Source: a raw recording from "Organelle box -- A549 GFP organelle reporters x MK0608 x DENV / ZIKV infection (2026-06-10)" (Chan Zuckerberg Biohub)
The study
Live A549 human lung adenocarcinoma cells carry one GFP organelle marker and one mCherry virus reporter. Wells are uninfected or infected, with the viral replication inhibitor MK-0608 (30 µM in this marker's drug wells) or DMSO, its solvent.

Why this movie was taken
It is one of 11 fields from well C3, dengue virus plus DMSO; fields may overlap and are not independent replicates. Nobody chose it for what it shows. Top left: GFP-G3BP1, a stress-granule marker (maximum projection, perhaps not the cells' full depth). Top right: label-free phase, one plane. Bottom left: mCherry pAL40, the dengue infection sensor; from general knowledge, not the record, such sensors sit in the endoplasmic reticulum and enter the nucleus once cut by the viral protease. Bottom right: merge, GFP green, mCherry magenta. Spinning-disk confocal, 0.352 µm per pixel. Four frames, at 0, 6, 12 and 18 h after the first; filming began a few hours after virus was added, dose not given. Cells can move, divide or detach unseen between frames. Contrast is fixed (gamma 0.7); bright parts can saturate. Bleaching, drift and focus are uncorrected; the first frame is dim and mostly out of focus, so a poor baseline.

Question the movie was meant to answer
How do the distributions of G3BP1 and the dengue sensor compare between frames in virus-exposed cells without the drug?

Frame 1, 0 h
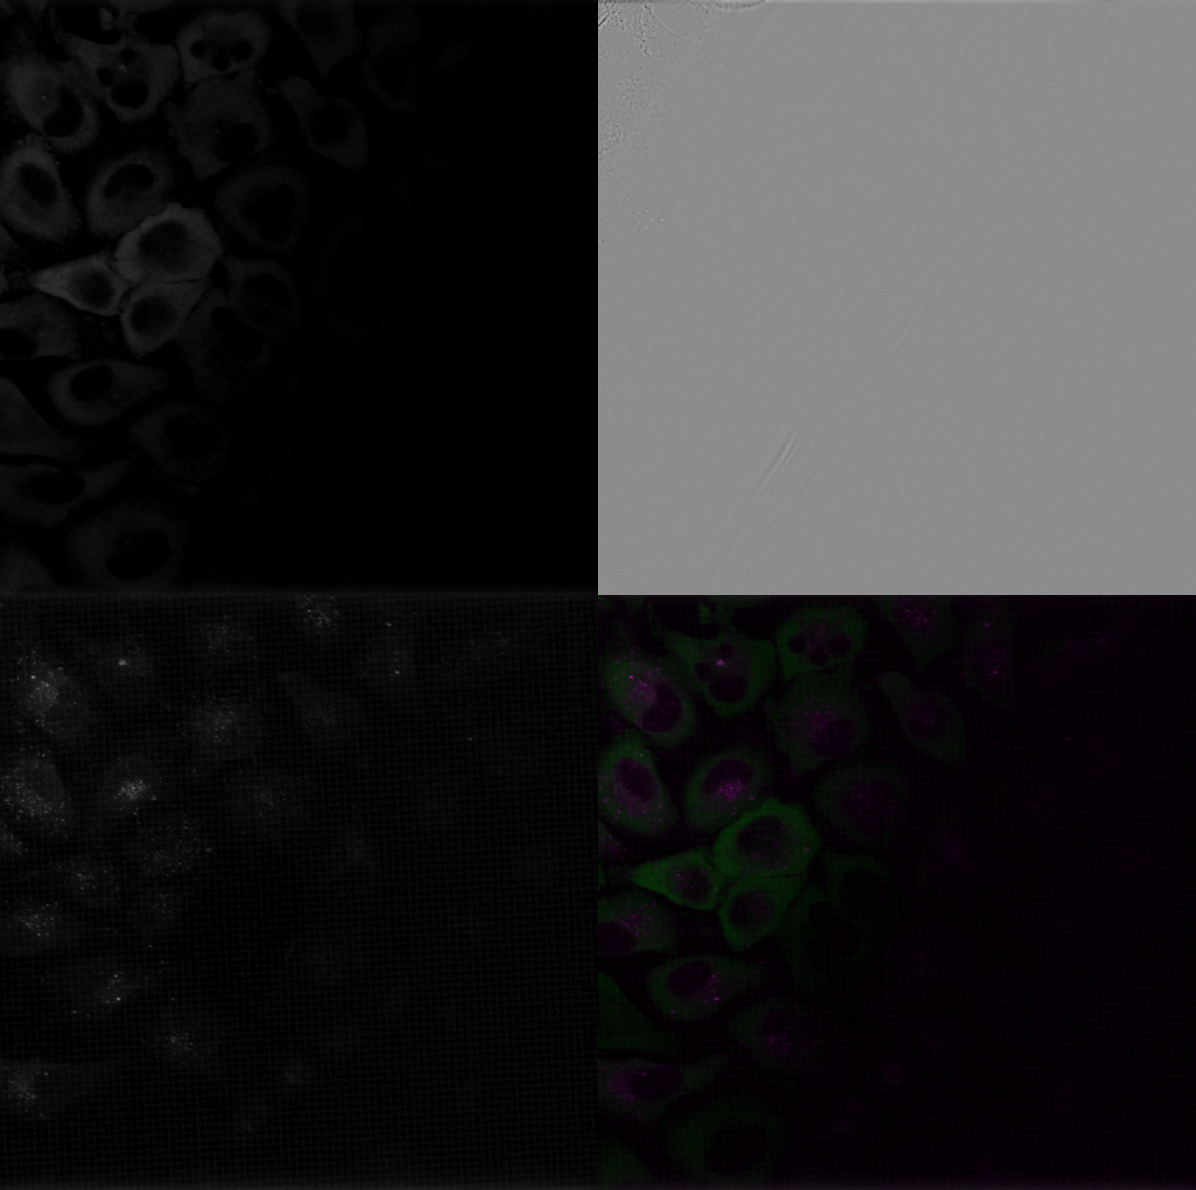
These A549 lung cells carry two reporters that ask whether dengue has begun making its proteins and whether the host answers with stress granules. G3BP1 is an RNA-binding protein normally spread through the cytosol; when stress stalls translation, it condenses with the released mRNAs into granules. In other work, dengue often suppresses that response. Dengue translates its genome at the endoplasmic reticulum, where its protease cuts the viral polyprotein; the same cut should free the sensor's mCherry to enter the nucleus. With only DMSO present, nothing blocks viral replication.

In the cells that can be judged, G3BP1 is still in its dispersed, unstressed form: it fills the cytoplasm smoothly, leaves nuclei dark and forms no clear granules. Three touching cells are brighter, probably from higher expression or better focus. The sensor lies mostly in puncta clustered near nuclei, with a faint haze, rather than an obvious reticulum. The puncta are possibly mCherry persisting in lysosomes. Some nuclei look tinted in the merge, mainly because G3BP1 is absent there; no nucleus is clearly filled with sensor. So neither protease activity nor stress granules is evident a few hours after virus addition, but much of the field is out of focus, so early infection or small granules could be missed.

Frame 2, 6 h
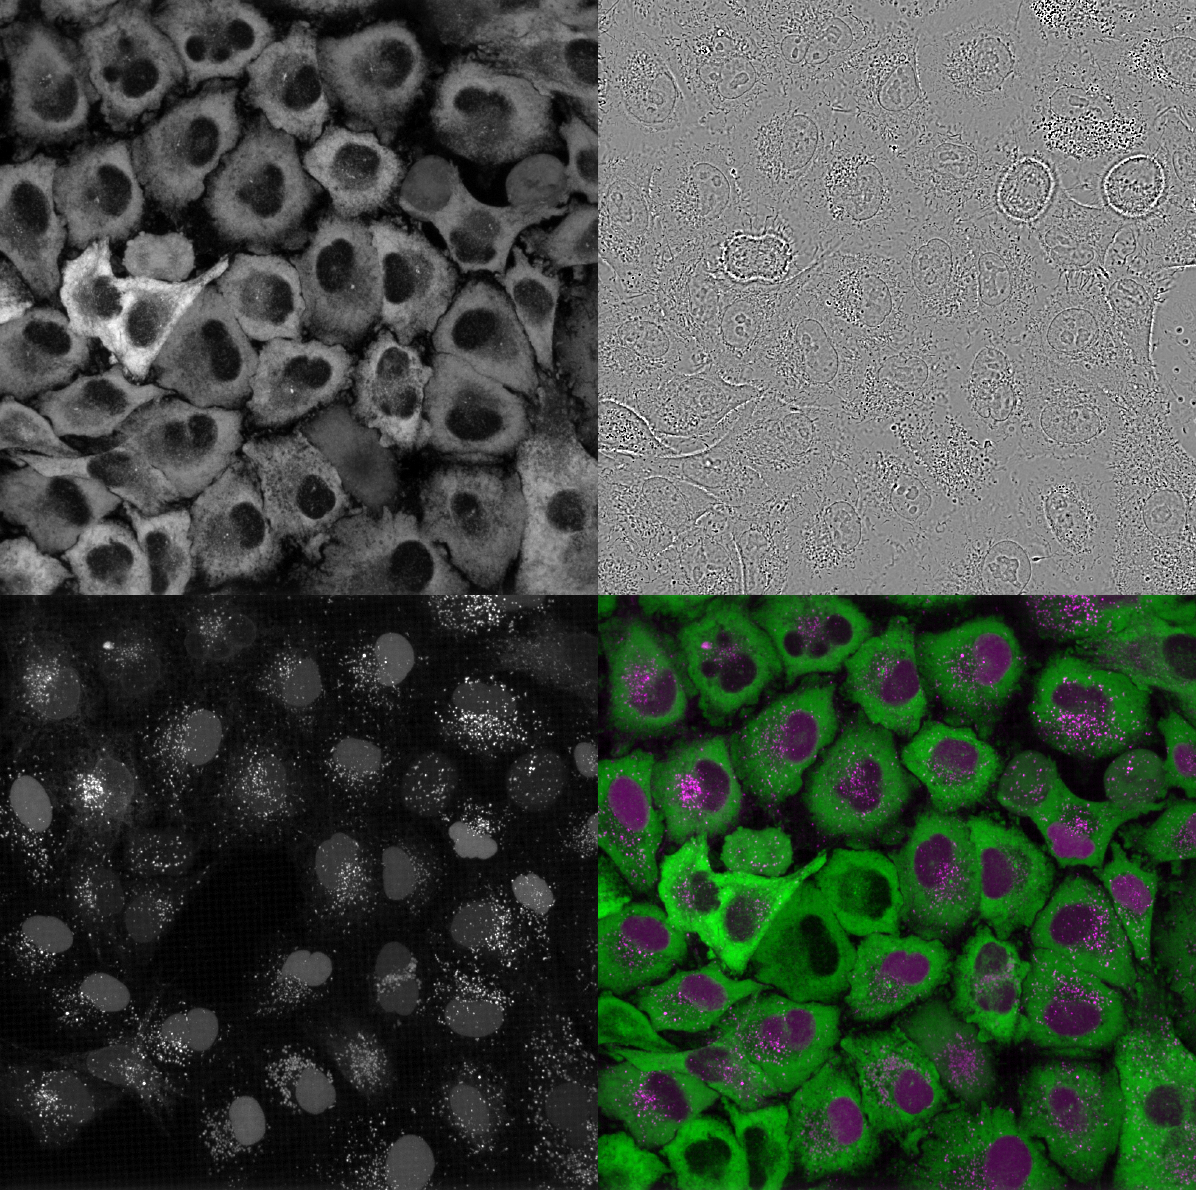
Dengue's protease is probably now active in many of these cells: the sensor's mCherry evenly fills many nuclei, as expected once it is cut free and imported. In about 15 of 38 measurable nuclei it is at least twice as bright as in the nearby cytoplasm. Nuclear levels vary widely between neighbours, perhaps because infection stage, sensor expression or both differ. The poorly focused first frame hides the rise here, but a sharper field of the same well had no filled nuclei at 0 h, and uninfected cells filmed the same way show none at any time, so the filling is not baseline. A few G3BP1-expressing cells have almost no mCherry; such cells also occur in uninfected wells, so they probably lack the sensor and cannot report infection. Perinuclear puncta persist beside filled nuclei, as they do in uninfected cells, consistent with a separate, possibly lysosomal, pool.

G3BP1 remains dispersed through the cytoplasm even where nuclei are mCherry-filled. Only sparse small dots appear, no more than in uninfected cells; dengue may be suppressing stress granules, or none was triggered. The brightest G3BP1 cells still stand out in good focus, favouring higher expression. Cells are still dividing: a two-lobed rounded cell beside the brightest pair has two parallel bands that exclude G3BP1, probably separating chromosomes in anaphase. Two other rounded cells have lost their dark nucleus and are probably also in mitosis.

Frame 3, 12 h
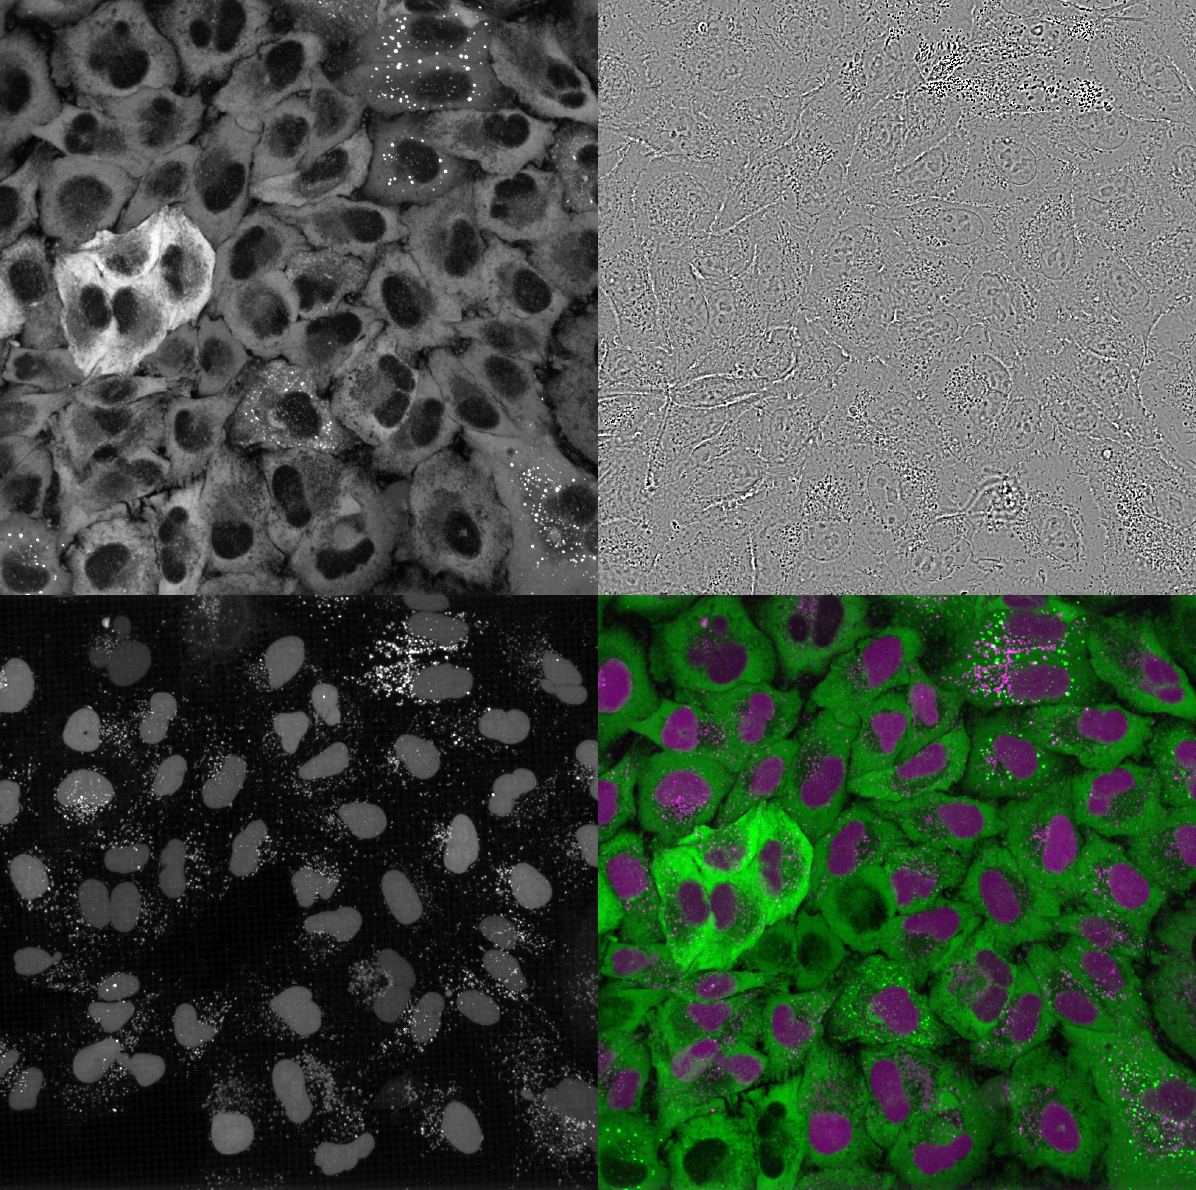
A minority of cells have now formed what look like true stress granules, while most keep G3BP1 dispersed. About seven cells carry bright, discrete G3BP1 foci scattered around the nucleus, and in some the surrounding cytosol is relatively dim, as expected if protein is drawn into condensates. Uninfected cells filmed the same way never show such groups. A plausible trigger is viral double-stranded RNA activating PKR, which stalls translation; in A549 cells infected with dengue 4, PKR-dependent eIF2α phosphorylation appears only after 12 h of infection (PMC10653888). Other stress could do it. Most granule-bearing cells have mCherry-filled nuclei, but so do many neighbours without granules, so sensor cleavage alone does not predict the response. Suppression by dengue could explain this, as could later onset or transient granules missed between frames. One granule-bearing cell lacks visible sensor, so its infection status is unknown. In two granule-bearing cells G3BP1 also gathers beside the nucleus, as a small mottled clump in one and a faint crescent in a nuclear indentation in the other.

Nearly every sensor-expressing nucleus is now filled, and more evenly than at 6 h. Median nuclear mCherry has about doubled while the cytoplasmic haze has roughly halved, so sensor is moving out of the cytoplasm, consistent with protease activity spreading; uninfected nuclei stay unfilled. The layer is more crowded and the earlier rounded cells are gone. The brightest cluster has four nuclei instead of the original three, so its anaphase cell probably completed division.

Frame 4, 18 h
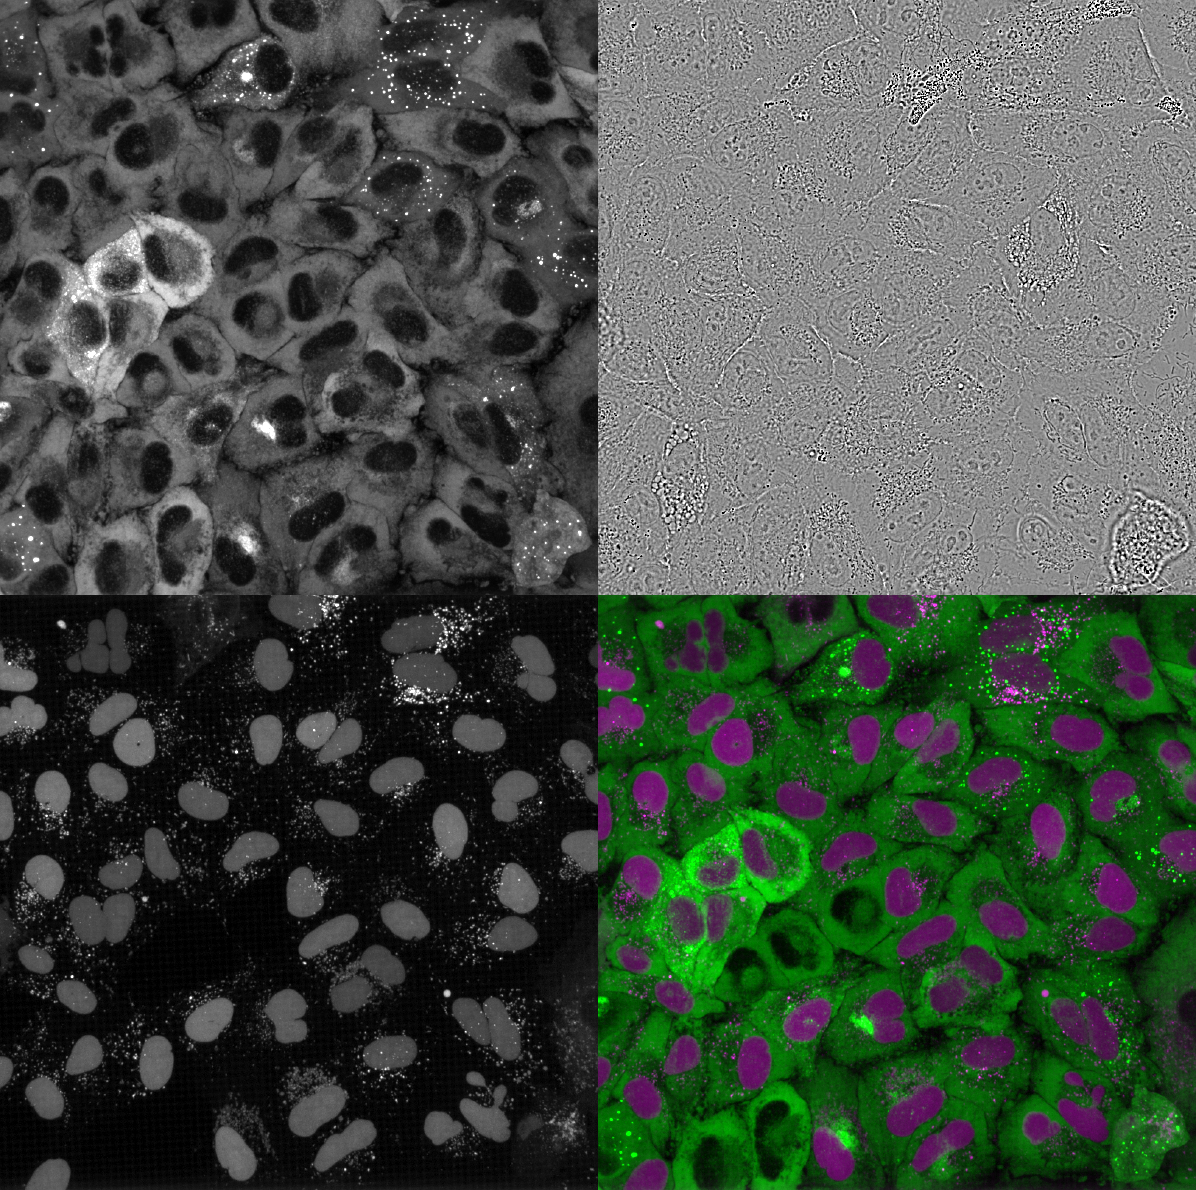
G3BP1 now gathers in two different ways. Scattered foci that look like stress granules occur in about eleven cells, more than at 12 h, and finer speckles appear in part of the brightest cluster. The granule-bearing pair and a neighbour below it still carry foci, so the response is either sustained or recurrent there.

The second pattern, only hinted at in two cells at 12 h, is a dense, irregular mass beside the nucleus, often in its indentation, seen strongly in about four cells and faintly in others. One strong mass lies in what is probably the same central cell that at 12 h carried scattered foci and a faint crescent in its nuclear notch; its foci are now largely gone, so G3BP1 may have moved from granules into the mass, although nothing was filmed in between. Dengue remodels perinuclear ER into replication compartments, and G3BP1 binds dengue's noncoding subgenomic RNA and lies with it in cytoplasmic puncta in other work (PMC4081823), so these masses may be G3BP1 held by viral RNA; an aggresome-like deposit is an alternative. They do not match the mCherry puncta, which argues against the same, possibly lysosomal, pool.

Nuclear mCherry rises only about 15%, and little haze is left in the cytoplasm, so the relocation has probably plateaued because most cleavable sensor is already cut, while G3BP1 keeps reorganizing. One granule-bearing cell is retracted and rough-edged, with little nuclear mCherry, so it is probably detaching or dying. Most cells still keep G3BP1 dispersed.

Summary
Dengue translates its genome at the endoplasmic reticulum, where its protease should cut the sensor and release mCherry to the nucleus. G3BP1 normally disperses through the cytosol and condenses into stress granules when translation stalls. At 0 h, G3BP1 was smooth and no nucleus was clearly filled with mCherry in the cells in focus. By 6 h, many nuclei contained mCherry at varied levels, probably reflecting protease activity, while G3BP1 stayed dispersed. By 12 h, nearly all sensor-expressing nuclei were filled and the cytoplasmic haze had roughly halved, but only about seven cells carried obvious G3BP1 foci. By 18 h, about eleven cells carried foci, and about four held strong G3BP1 masses beside the nucleus, while nuclear mCherry changed little. Most cells kept G3BP1 dispersed throughout. The sensor's response therefore came before G3BP1 reorganization and was far more widespread. That fits suppression of stress granules by dengue in most cells (PMC5225315), with escape in some, but equally a late trigger: in A549 cells infected with dengue 4, PKR-dependent eIF2α phosphorylation appears only after 12 h and peaks at 24 h (PMC10653888). Cells kept dividing, with a probable anaphase at 6 h.

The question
Largely answered for this field. The sensor's mCherry shifts from mainly perinuclear puncta (0 h) to unevenly filled nuclei (6 h), then to widespread nuclear filling (12 and 18 h), with puncta persisting. Nuclei at least twice as bright as nearby cytoplasm make up about 39%, 65% and 75% of those measured at 6, 12 and 18 h, counting cells without sensor. G3BP1 is dispersed at 0 and 6 h, apart from sparse dots, forms obvious foci in a minority at 12 h, and forms foci plus perinuclear masses at 18 h. The 0 h frame is too poorly focused to measure the initial rise. Nuclear mCherry occurs with and without foci, and at least one cell with foci lacks visible sensor. Three uninfected fields show almost no nuclear filling (at most 2% of nuclei) and no grouped foci at any time, and another field of this well repeats both changes, so both go with infection. In one infected field with MK-0608, filling was delayed (none at 6 h, about 27% at 12 h, 47% at 18 h) and foci were confined to a few cells. That supports dependence on replication for the sensor, but these are single wells, and some foci there preceded nuclear filling.

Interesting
1. G3BP1 forms dense masses in nuclear indentations at 18 h. In what is probably the same cell, scattered foci with a faint perinuclear crescent at 12 h gave way to one such mass, so granules may merge or hand over their G3BP1. Faint smooth patches also occur in cells without visible sensor and in uninfected cells, so only the strong masses look infection-linked. They could be G3BP1 held by viral RNA, or aggregates. Staining for double-stranded RNA, NS3 and vimentin, plus imaging every few minutes between 12 and 18 h, would help separate these.

2. The granule-bearing pair is packed with phase-dense particles and bright mCherry puncta at 12 h. Lysosomal or metabolic stress might promote granules there; this is a tentative link, since a similar cell at 6 h had dispersed G3BP1. Lysosome and lipid dyes, followed by frequent imaging, could test it.

3. That pair's nuclear mCherry is about 10% dimmer at 18 h than at 12 h, while a granule-bearing neighbour's is unchanged. Stalled translation might reduce sensor supply, but so small a drop could come from focus or nuclear shape. My confidence is low. Puromycin labelling and phospho-eIF2α staining, with PKR knockout, would test whether translation is blocked and why.

